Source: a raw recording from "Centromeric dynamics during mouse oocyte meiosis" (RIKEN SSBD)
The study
The project holds confocal time-lapses of mouse oocytes in meiosis, on SUMO, PIAS ligases, Sgo2 and PP2A at centromeres, and on centromeric cohesion.

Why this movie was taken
It is one of several recordings of oocytes expressing a double-tagged fusion, mEGFP-Rec8f(nc)-mCherry-CENP-C, placed at kinetochores. By its name the Rec8 fragment here is non-cleavable; sister movies carry a cleavable version. The set was presumably made to compare the two, since cutting between the tags could separate green from magenta (inferred from the design). Left: fluorescence, mEGFP green and mCherry magenta, probably both on the fusion (the archive's colour key seems copied from another set); overlap looks white. Right: transmitted light, middle plane. 270 frames, about 2.01 min apart, 0 to 539.9 min; 35 µm field, 0.138 µm per pixel. The stage at the first frame is not recorded and no treatment time is given. Fluorescence is a maximum projection of 5 planes 3.9 µm apart, so depth is lost and spots between planes may be missed. Smoothed, gamma 0.8, fixed contrast, bleaching uncorrected; one frame is black. Whole-field jumps are probably microscope re-centring.

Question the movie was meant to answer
With a non-cleavable Rec8 fragment, how do the green and magenta signals at kinetochores behave relative to each other over time?

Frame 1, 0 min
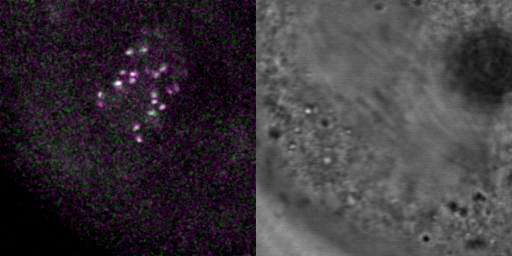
This is a mouse oocyte in meiosis, whose chromosomes are held together by cohesin containing Rec8. In normal oocytes, APC/C activation destroys securin and cyclin B and frees separase, which cuts arm Rec8 at anaphase I. Sgo2-PP2A shields centromeric Rec8 so that sister chromatids stay together until meiosis II.

The probe puts a Rec8 fragment between mEGFP and mCherry and anchors it to kinetochores through CENP-C. If separase cut a cleavable fragment, mEGFP should diffuse away while mCherry-CENP-C stays. The non-cleavable fragment should keep both tags together, so it tests whether any mEGFP loss comes from something other than cleavage, such as bleaching or turnover.

At this moment the fusion is loaded on kinetochores, and most of the roughly twenty visible spots carry both tags. mCherry is somewhat the stronger overall, but the two display scales are independent, so this is a baseline rather than evidence of mEGFP loss. The chromosomes probably sit on a spindle lying along the nearby cortex, in a smooth, faintly streaked zone that excludes granular cytoplasm. Their kinetochores form two loose rows about 5.5 µm apart. Such a gap suits homologous kinetochores of stretched meiosis I bivalents, in late metaphase I or just entering anaphase, better than the closely paired sisters of meiosis II, though one frame cannot prove it.

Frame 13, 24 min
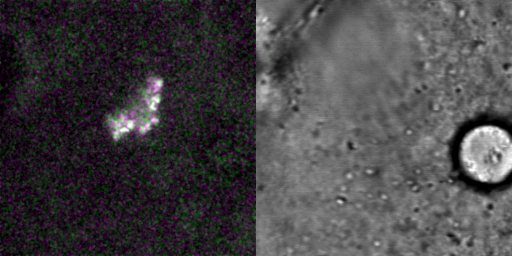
The oocyte divides its chromosomes over this interval. The two kinetochore rows are 5.5-6 µm apart at 0-2 min, then about 8 µm at 4 min, 13 µm at 6 min and 22 µm at 8 min, so the spindle begins pulling them apart at 2-4 min and moves them fastest at 6-8 min, at nearly 5 µm per minute. At 10-12 min the cortex beside the spindle folds in and a boundary crosses the clear spindle zone between the sets, probably the cytokinetic furrow of polar body extrusion. The wide separation and absence of recorded activation favour anaphase I, though they do not prove it.

Separase must have cut endogenous cohesin for this, yet the kinetochores keep both tags. mEGFP does not fall relative to mCherry but rises slightly, from about 0.8 to 1.0 on the display scale between 8 and 10 min, the opposite of cleavage. In two sister oocytes with the cleavable fragment, mEGFP drops to about half of mCherry within roughly 10 min of anaphase.

From 8 to 24 min the set still in view compacts, gains a haze between kinetochores and roughly triples its summed signal in both channels. Crowding alone should not add signal, so more fusion may be binding chromatin or kinetochores as Cdk1 activity falls, although chromosomes gathering into the sampled planes could contribute.

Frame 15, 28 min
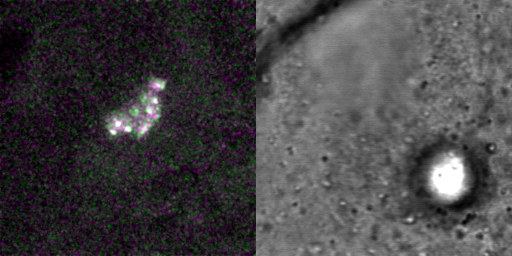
The oocyte seems to have finished moving chromosomes and is in late anaphase or telophase. From 24 to 28 min the visible set stays one compact arc, with kinetochores shuffling only slightly. It lies at the inner edge of the smooth spindle zone, which now meets a crisper dark boundary on its far side. That boundary is probably the furrow or the new oocyte-polar body interface, so this is likely the set kept by the oocyte. The zone's faint streaks are less distinct, perhaps as midzone microtubules reorganise, although a focal shift could do the same.

Most kinetochores still carry both mEGFP and mCherry, so the non-cleavable linker shows no detectable loss of mEGFP after anaphase. Small colour differences between spots are within frame-to-frame noise.

The large refractile sphere, probably an oil droplet left by microinjection, shifts about 6 µm relative to the chromosomes and defocuses, suggesting that cytoplasm is flowing during division or the cell is turning.

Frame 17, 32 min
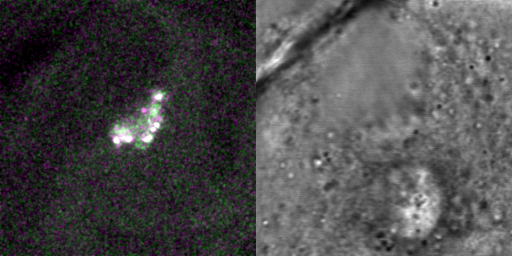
The oocyte holds its chromosome set in place while the cytoplasm around it keeps flowing, so the spindle remnant probably still anchors the chromosomes. The droplet moves about another 5 µm toward the cell interior, and the granules rearrange, but the arc barely shifts. The droplet's bright centre becomes mottled, suggesting that it is moving through the focal plane, although this makes "oil droplet" less certain.

Within the arc, the brightest kinetochores now line the edge facing away from the furrow, with a haze on the inner side. That is the layout expected when kinetochores lead toward the pole and chromosome arms trail, with some fusion probably on chromatin.

The boundary beyond the smooth zone now shows a bright gap, and faint background fluorescence lies on both sides of it. This supports, without proving, a cleft separating oocyte from polar body.

Both tags persist on most kinetochores. One mCherry-rich spot appears only at 32 min, so it is not evidence of mEGFP loss.

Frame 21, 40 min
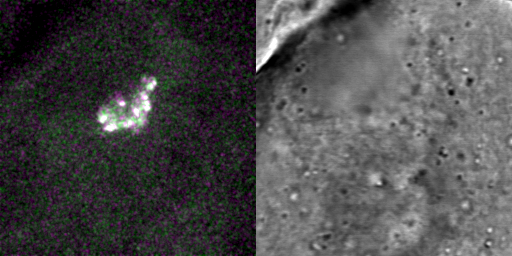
The oocyte keeps its chromosomes together after anaphase while the set turns or loosens slightly. The arc fills to a broad oval by 34 min, then opens to an incomplete ring by 38-40 min, with the brightest kinetochores around its rim and haze inside. Chromosomes arranged around the spindle axis and viewed at a changing tilt could produce this, as could real spreading. One small cluster stays at the tip nearest the cortex, still close to the rest, so it need not be a lagging chromosome.

Most kinetochores retain mEGFP and mCherry. A spot on the inner side, near where the mCherry-rich one lay at 32 min, carries both tags by 40 min, which again argues against selective mEGFP loss.

The cleft now borders granular material on its far side, consistent with a polar body. The droplet fades abruptly by 34 min, leaving a faint rounded patch, so a focal change or cell rolling may explain more of its earlier movement than I credited to cytoplasmic flow.

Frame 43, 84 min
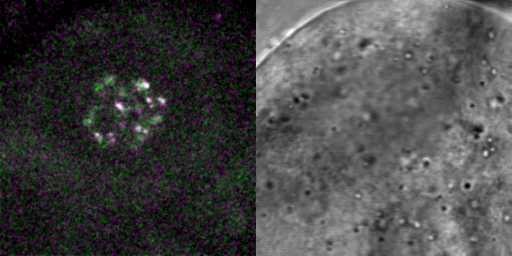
The oocyte probably moves from the gap between divisions into prometaphase II. Its chromosomes stay in one compact, hazy cluster through 62 min and loosen slightly by 70 min. By 76 min they have separated into discrete kinetochores, and by 84 min these occupy a round area about 10-11 µm across. A forming nucleus is unlikely, as no clear nuclear outline appears. The open ring at 40 min had closed by 48 min, so it was not the start of this spreading.

Both tags are brightest at about 46-56 min, then lose roughly a third of their signal by 58-62 min while the cluster is still compact. That early drop suggests that some fusion really leaves the chromosomes, as rising Cdk1 activity might cause, rather than merely being less crowded. Later spreading, pulled by new spindle microtubules, thins the haze further, and bleaching or kinetochores lost between planes may add to the dimming.

Granules gradually enter the smooth zone and its edges fade, consistent with dismantling of the old spindle, although the cell or focus also shifts.

mEGFP and mCherry fall together, keeping a displayed ratio of about 1.0-1.1. At 84 min some kinetochores look mEGFP-rich and others mCherry-rich. Cleavage would remove mEGFP only, so this mixture suggests noise or movement between channels.

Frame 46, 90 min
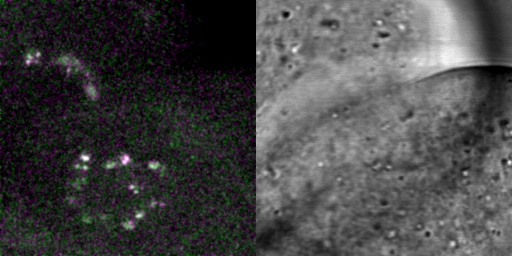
The oocyte continues into what is probably prometaphase II: its kinetochores spread from about 11 to 13 µm across, and by 90 min most lie around an open ring, with few inside. In mouse oocytes, prometaphase chromosomes often form a belt around the growing spindle. An end-on view of one would look like this, although kinetochores lost between planes could also empty the centre.

The sister set enters the field at 88 min and by 90 min forms a hazy arc with one tight cluster, about 18 µm away in the neighbouring cell, probably the polar body. The two cells press together beneath a wedge of outside medium, strongly supporting completed cytokinesis. Both sets shift with this boundary, so this is no chromosome transport.

The neighbour's haze suggests chromatin that remains compact while the oocyte's chromosomes disperse. Both sets retain mEGFP and mCherry, so neither shows selective mEGFP loss after division. Their brightnesses are not directly comparable because the neighbour's set, previously out of view, may have bleached less.

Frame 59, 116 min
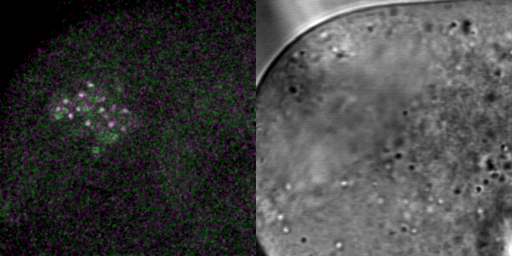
The oocyte is probably still in prometaphase II, with its chromosomes beginning to gather on a new spindle. The kinetochores first scatter, reaching about 16 µm across at 98 min. They split into looser groups at 104-108 min, then pack into one patch about 10 µm across by 110-116 min. A close pair lies apart on the side toward the cortex at 102, 104 and 106 min, moving from about 10 to 8 µm from the group's centre, and is no longer apart at 108 min. That is what a late-congressing chromosome with two sister kinetochores would do, although its arrival is not seen. Another outlier lies on the opposite side at 108 and 110 min and is gone by 112 min. The ring at 90 min filled by 94 min, so a stable chromosome belt seen end-on now looks less likely.

A smooth zone excluding granules becomes clear around the chromosomes by 112-116 min, as a growing spindle would produce, although rolling or refocusing may also reveal it. No metaphase plate is evident; tilt could hide one.

The polar body's set largely leaves view. In the oocyte, mEGFP and mCherry both stay on kinetochores despite dimming, in nearly constant proportion. Some spots favour mCherry and others mEGFP, so selective mEGFP loss remains unsupported.

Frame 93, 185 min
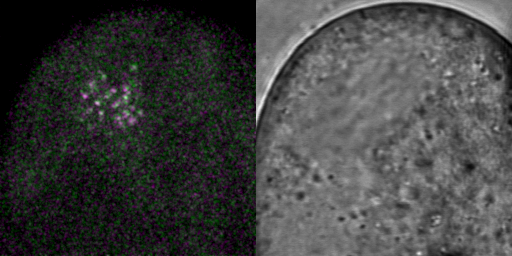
The oocyte is probably assembling its meiosis II spindle and moving into late prometaphase or early metaphase. The zone around the chromosomes becomes a sharply bounded, elongated area of fine streaks, about 20 µm long by 173-185 min. Its persistence while the cell shifts makes a growing spindle more likely than the refocusing I allowed for at 116 min.

The kinetochores hold near mid-spindle and tighten from about 10-11 µm across at 128-151 min to 8-9 µm by 163 min, as microtubule attachments and chromosome-arm forces would produce. The outliers toward the cortex at 138 and 151 min are no longer apart by 163 min, consistent with late congression, though tracking is impossible. No narrow plate or separation into two sets appears, so anaphase II has not begun. Mature oocytes normally wait at metaphase II until activation.

Both tags remain on kinetochores. mCherry looks somewhat stronger at 185 min, but 173 min is still mixed, so this is not yet selective mEGFP loss.

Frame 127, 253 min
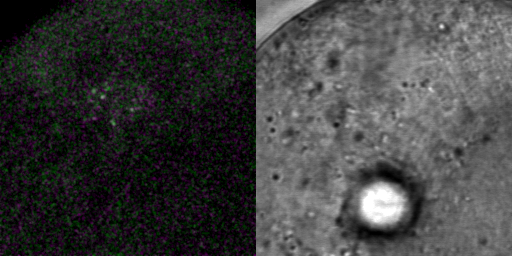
The oocyte probably stays at late prometaphase or metaphase II, with its spindle turning relative to the optical axis. The elongated spindle zone becomes a rounder clear area about 11-13 µm across by 207 min and keeps that form through about 251 min, as a spindle viewed more end-on would. Kinetochores stay in a round group about 8-10 µm across, centred a few micrometres from the clear area, which suggests a tilted spindle. A metaphase plate seen face-on could look like this, so the missing narrow plate is not evidence against alignment. No second set appears, so I see no anaphase II.

The droplet comes into view at about 200 min and approaches the chromosomes, from roughly 24 µm away at 207 min to 14 µm at 253 min, while the chromosomes keep about 13-14 µm from the cortex. Central cytoplasm may be flowing toward the spindle, as it does in other meiosis II oocytes (PMC4966953), although rolling could also bring the droplet nearer.

Both tags fade together with the cytoplasmic background from about 220 min, as they would if the spindle sinks deeper or tilts. At 253 min most kinetochores and the clear zone vanish in one frame, which points to focus. The few remaining spots retain or even favour mEGFP, so the mCherry bias at 185 min did not develop into selective mEGFP loss.

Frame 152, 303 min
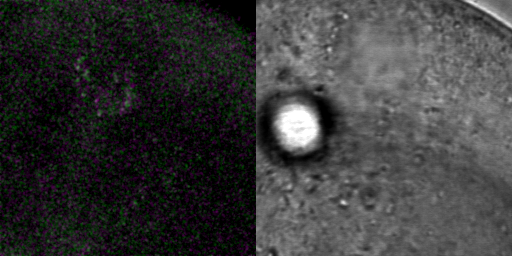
The oocyte probably remains at late prometaphase or metaphase II. Its kinetochores are visible again by 255 min and distinct across about 10 by 7 µm by 269-277 min, so their fading at 253 min was mostly focal drift or rolling. The clear zone, probably the spindle, also returns.

Few kinetochores are visible at 287 min, but at 293 min they reappear as an open ring about 8 µm across, and by 303 min they form a broken arc along the zone's inner edge. They show best at 293 min, when the droplet's edge is also sharp, so much of this change is focus. A tilted or bent chromosome plate only partly sampled by the widely spaced planes could look like this. The gap is unlikely to mark anaphase II, because the pieces do not move steadily apart.

The droplet no longer approaches but swings roughly 60° around the chromosomes at a nearly constant 11-14 µm, and the nearest cortex swings the same way, suggesting that the cell turns. The clear zone stays on the same side of the kinetochores, so rigid rotation in the plane is not the whole explanation, and cytoplasm may be circulating around the spindle.

Both tags persist at 269-303 min, without a consistent colour shift. The signal is now close to noise, so partial mEGFP loss could go undetected.

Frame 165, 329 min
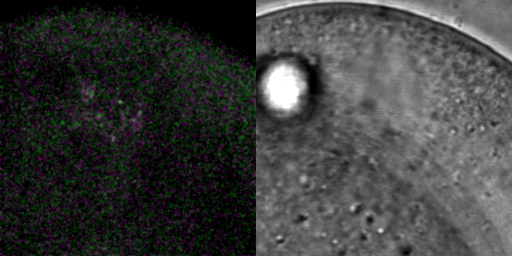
The oocyte probably still holds its chromosomes on the meiosis II spindle, with no sign of anaphase II. The left and right kinetochore clusters were about 7-8 µm apart at 303 min and remain so at 321 and 329 min, with other spots between them. Separating chromatids should move progressively apart, so this supports an unevenly sampled or tilted plate. Kinetochores and clear zone fade together at 317 min and return by 321 min, so this is focus or rolling, not loss of the fusion.

The chromosomes keep roughly the same distance from the visible cortex and the same side of the clear zone, while the droplet moves about 9-10 µm past them toward the cortex, fastest before about 311 min. Cytoplasmic flow around an anchored spindle could do this, weakening my whole-cell turning interpretation at 303 min, although out-of-plane rolling remains possible.

mEGFP and mCherry both persist near noise, and the varying spot colours show no selective mEGFP loss.

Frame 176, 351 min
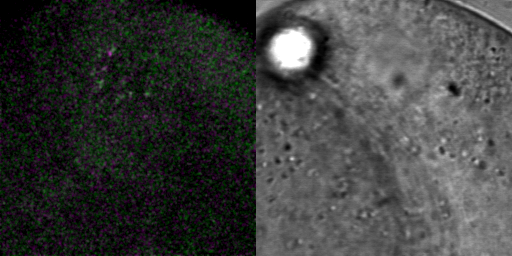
The oocyte probably remains arrested at metaphase II, as a mature egg does when APC/C stays inhibited and nothing activates it. The outer kinetochore clusters stay about 8 µm apart at 329, 343, 347 and 351 min, so chromatids are not being pulled progressively apart. The kinetochores form an open, V-shaped arc around the inner side of the clear zone, clearest at 343 min. A bent or tilted plate facing one half of the spindle could produce this, although missing depth may exaggerate the bend. Their weakness at 333 and 341 min is brief, so it reflects sampling rather than loss.

The droplet now keeps to about 12 µm from the chromosomes, wavering by a micrometre or two, so the earlier movement past the spindle has largely stopped. A granule-poor, streaked band deeper in the cell becomes steeper. This could be sheared cytoplasm, but an out-of-focus cell edge or slight rolling is equally possible.

Spots look mCherry-rich at 337 min, more mEGFP-rich at 343 min and mixed at 351 min, so the near-noise signal still shows no selective mEGFP loss.

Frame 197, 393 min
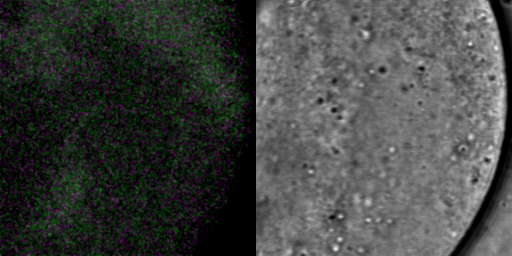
The oocyte's chromosomes finally leave the sampled volume, so its meiotic state can no longer be read. The kinetochores are still there at 353-355 min, vanish at 357 min, return at 359 min as one group about 7-8 µm across, fade by 363 min and stay absent from 365 to 393 min. They show when the droplet's edge is sharp (353, 355 and 359 min) and vanish at 357 min when it blurs, with the cell hardly moving, so focus governs their visibility. Through 363 min they have not parted into two sets, so the probable metaphase II arrest held at least until then and separase-driven anaphase II is not shown.

From 365 min the droplet and cortex shift together by several micrometres, bringing another stretch of cortex into view, so the cell or field moved, rather than cytoplasm flowing. The streaked band travels out with them, making the cytoplasmic shear I suggested at 351 min less likely than an out-of-focus boundary. The clear spindle zone is lost with the chromosomes.

mEGFP and mCherry disappear, return and disappear together, unlike cleavage, which would leave mCherry-CENP-C on kinetochores. The remaining diffuse, mEGFP-leaning haze was already present, so it is probably unbound probe or autofluorescence, not newly released mEGFP.

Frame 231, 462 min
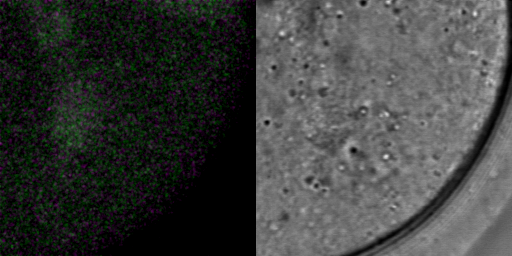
The oocyte shows no sign of dividing between 393 and 462 min: its visible cortex stays smooth and rounded inside what is probably the zona pellucida, with no furrow or second polar body. That fits continued metaphase II arrest, but much of the cell and all its chromosomes are out of view, so the arrest is not demonstrated. The cortex's alternating bright and dark rim reflects focus.

No kinetochore returns, so mEGFP and mCherry can no longer be compared. Isolated mCherry-rich specks at 428 and 450 min do not persist.

Granules rearrange between frames, by cytoplasmic flow or sampling at changing depth. The diffuse haze, however, keeps its broad patches and wavers with the cortex by up to about 10 µm, so the cell or field moves. The patches roughly match granule-rich cytoplasm rather than the smoother area between. This makes autofluorescent or probe-associated organelles more likely than the freely diffusing probe I allowed for at 393 min, although unequal accessible cytoplasm could also pattern a soluble protein.

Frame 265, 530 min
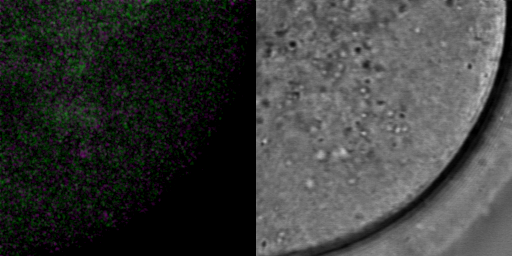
The oocyte still shows no sign of leaving its probable metaphase II arrest: the visible cortex stays smoothly rounded to 530 min, with no furrow or second polar body. With the spindle and chromosomes out of view, this remains weak evidence.

The droplet re-enters at the inner edge of the view from about 468 to 518 min. When last seen, the chromosomes lay about 12 µm from it, so they may be just outside the field or above or below the planes. No kinetochore comes back with it, and droplet and cytoplasm can move past the spindle, so this is only a guess.

A faint mCherry-rich spot recurs from about 474 to 530 min, roughly 5-7 µm from the main haze patch on its cortical side, and shifts with that patch as the cell or field wavers. It is probably a real structure, so I may have dismissed the earlier specks too quickly. It could be a lysosome, where mCherry usually outlasts mEGFP, an aggregate, or autofluorescent material. One isolated spot cannot be called a kinetochore that has lost mEGFP, and it does not show cleavage.

Granules become sparser beneath part of the cortex by 530 min, through cytoplasmic rearrangement or a different focal depth. The haze only loosely follows them, leaving autofluorescence versus unbound probe unresolved.

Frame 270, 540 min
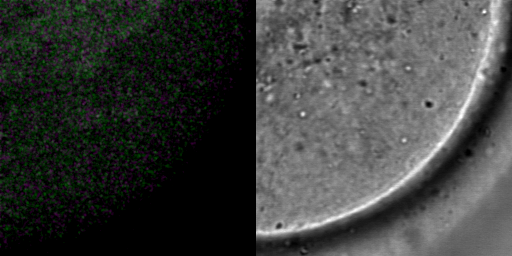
The oocyte does not visibly change meiotic state in these last ten minutes. Its cortex stays smooth, with no furrow or second polar body, which is compatible with metaphase II arrest but cannot establish it with the spindle out of view. The rim's abrupt switch from dark to bright at 540 min, along with different granules coming into view, fits a focal change rather than cortical remodelling.

The faint mCherry-rich spot seen at 530 min is not clearly recognisable afterwards, so my case for a persistent structure is weaker, although it may have left the sampled planes. The remaining dim fluorescence fills the cytoplasm and stops near the cortex, so it comes from the cell, either unbound probe or autofluorescence.

The useful comparison therefore ended at about 363 min, and was already near noise from about 250 min. mEGFP and mCherry stayed together through the first division, as expected for a non-cleavable linker, and no selective mEGFP loss emerged later, though near-noise signal could hide a partial loss. Anaphase II was never tested.

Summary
A mouse oocyte divides its chromosomes when APC/C frees separase to cut Rec8 cohesin. Sgo2-PP2A spares centromeric Rec8, so sister chromatids normally stay joined until meiosis II. Here CENP-C anchors a non-cleavable Rec8 fragment, flanked by mEGFP and mCherry, at kinetochores.

The oocyte was probably at the end of metaphase I or entering anaphase I at 0 min, with two kinetochore rows about 5.5 µm apart. The rows parted to about 8 µm by 4 min, 13 µm by 6 min and 22 µm by 8 min, and a probable polar body furrow appeared at 10-12 min. The retained chromosomes stayed compact until about 62 min, with haze between brighter kinetochores. They separated into discrete kinetochores by 76-84 min, scattered to about 16 µm by 98 min, then gathered as a clear, streaked spindle zone grew (112-185 min). The oocyte probably then held metaphase II, because no second separation appeared through 363 min. Kinetochores were out of the sampled volume from 365 min, so its later state is unknown.

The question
MEGFP and mCherry stay together at kinetochores through the first division. On the display scale their ratio is about 0.8 at 0-8 min, 0.97 at 10-22 min, 1.0-1.1 from 24 to 118 min and about 1.0 until 220 min, so mEGFP does not fall as separase acts and even gains slightly. Two other non-cleavable oocytes give similar flat values. The sensor can report cleavage: in two sister oocytes with the cleavable fragment the ratio falls from about 1.05 to 0.4-0.5 within roughly 10 min of anaphase I, while mCherry stays. It then climbs back to about 0.9 within 60-80 min, probably because uncut probe replaces cut probe, so the stretch soon after anaphase is the telling one, and here it shows no loss. This supports a role for the cleavable sequence in mEGFP loss rather than bleaching or general turnover.

After about 240 min the signal is near noise and partial mEGFP loss could be hidden. The ratios come from a fixed-contrast, smoothed projection and are comparative only. Anaphase II was not seen.

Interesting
1. The retained set gained about threefold in both tags from 8 to 24 min, peaked at 46-56 min with haze between kinetochores, and lost about a third before the chromosomes spread. A sister non-cleavable oocyte also brightens and compacts. I am fairly sure of the gain and loss, less of the cause: low Cdk1 activity may let CENP-C bind more, although compaction into the sampled planes would also help. Integrated intensity in dense z-stacks, with a chromatin marker and Cdk1 inhibition, would test this.

2. The chromosomes scattered before regathering (84-116 min), and a pair lying apart at 102-106 min was no longer apart by 108 min. This may reflect spindle assembly before stable attachment. I am fairly sure of the spreading, less of the mechanism. Imaging tubulin and tracking kinetochores in 3D, with and without nocodazole, would test it.

3. The droplet approached the chromosomes from about 24 to 14 µm (207-253 min), then swung about 100° around them at 11-14 µm by 329 min, while they kept roughly their distance from the cortex and the spindle zone stayed on one side. Cytoplasm may circulate past an anchored spindle: in other meiosis II oocytes central cytoplasm flows toward the actin cap (PMC4966953). Rolling is also possible, so confidence is low. Whole-cell 3D imaging with granule tracking, with and without Arp2/3 inhibition, could separate them.

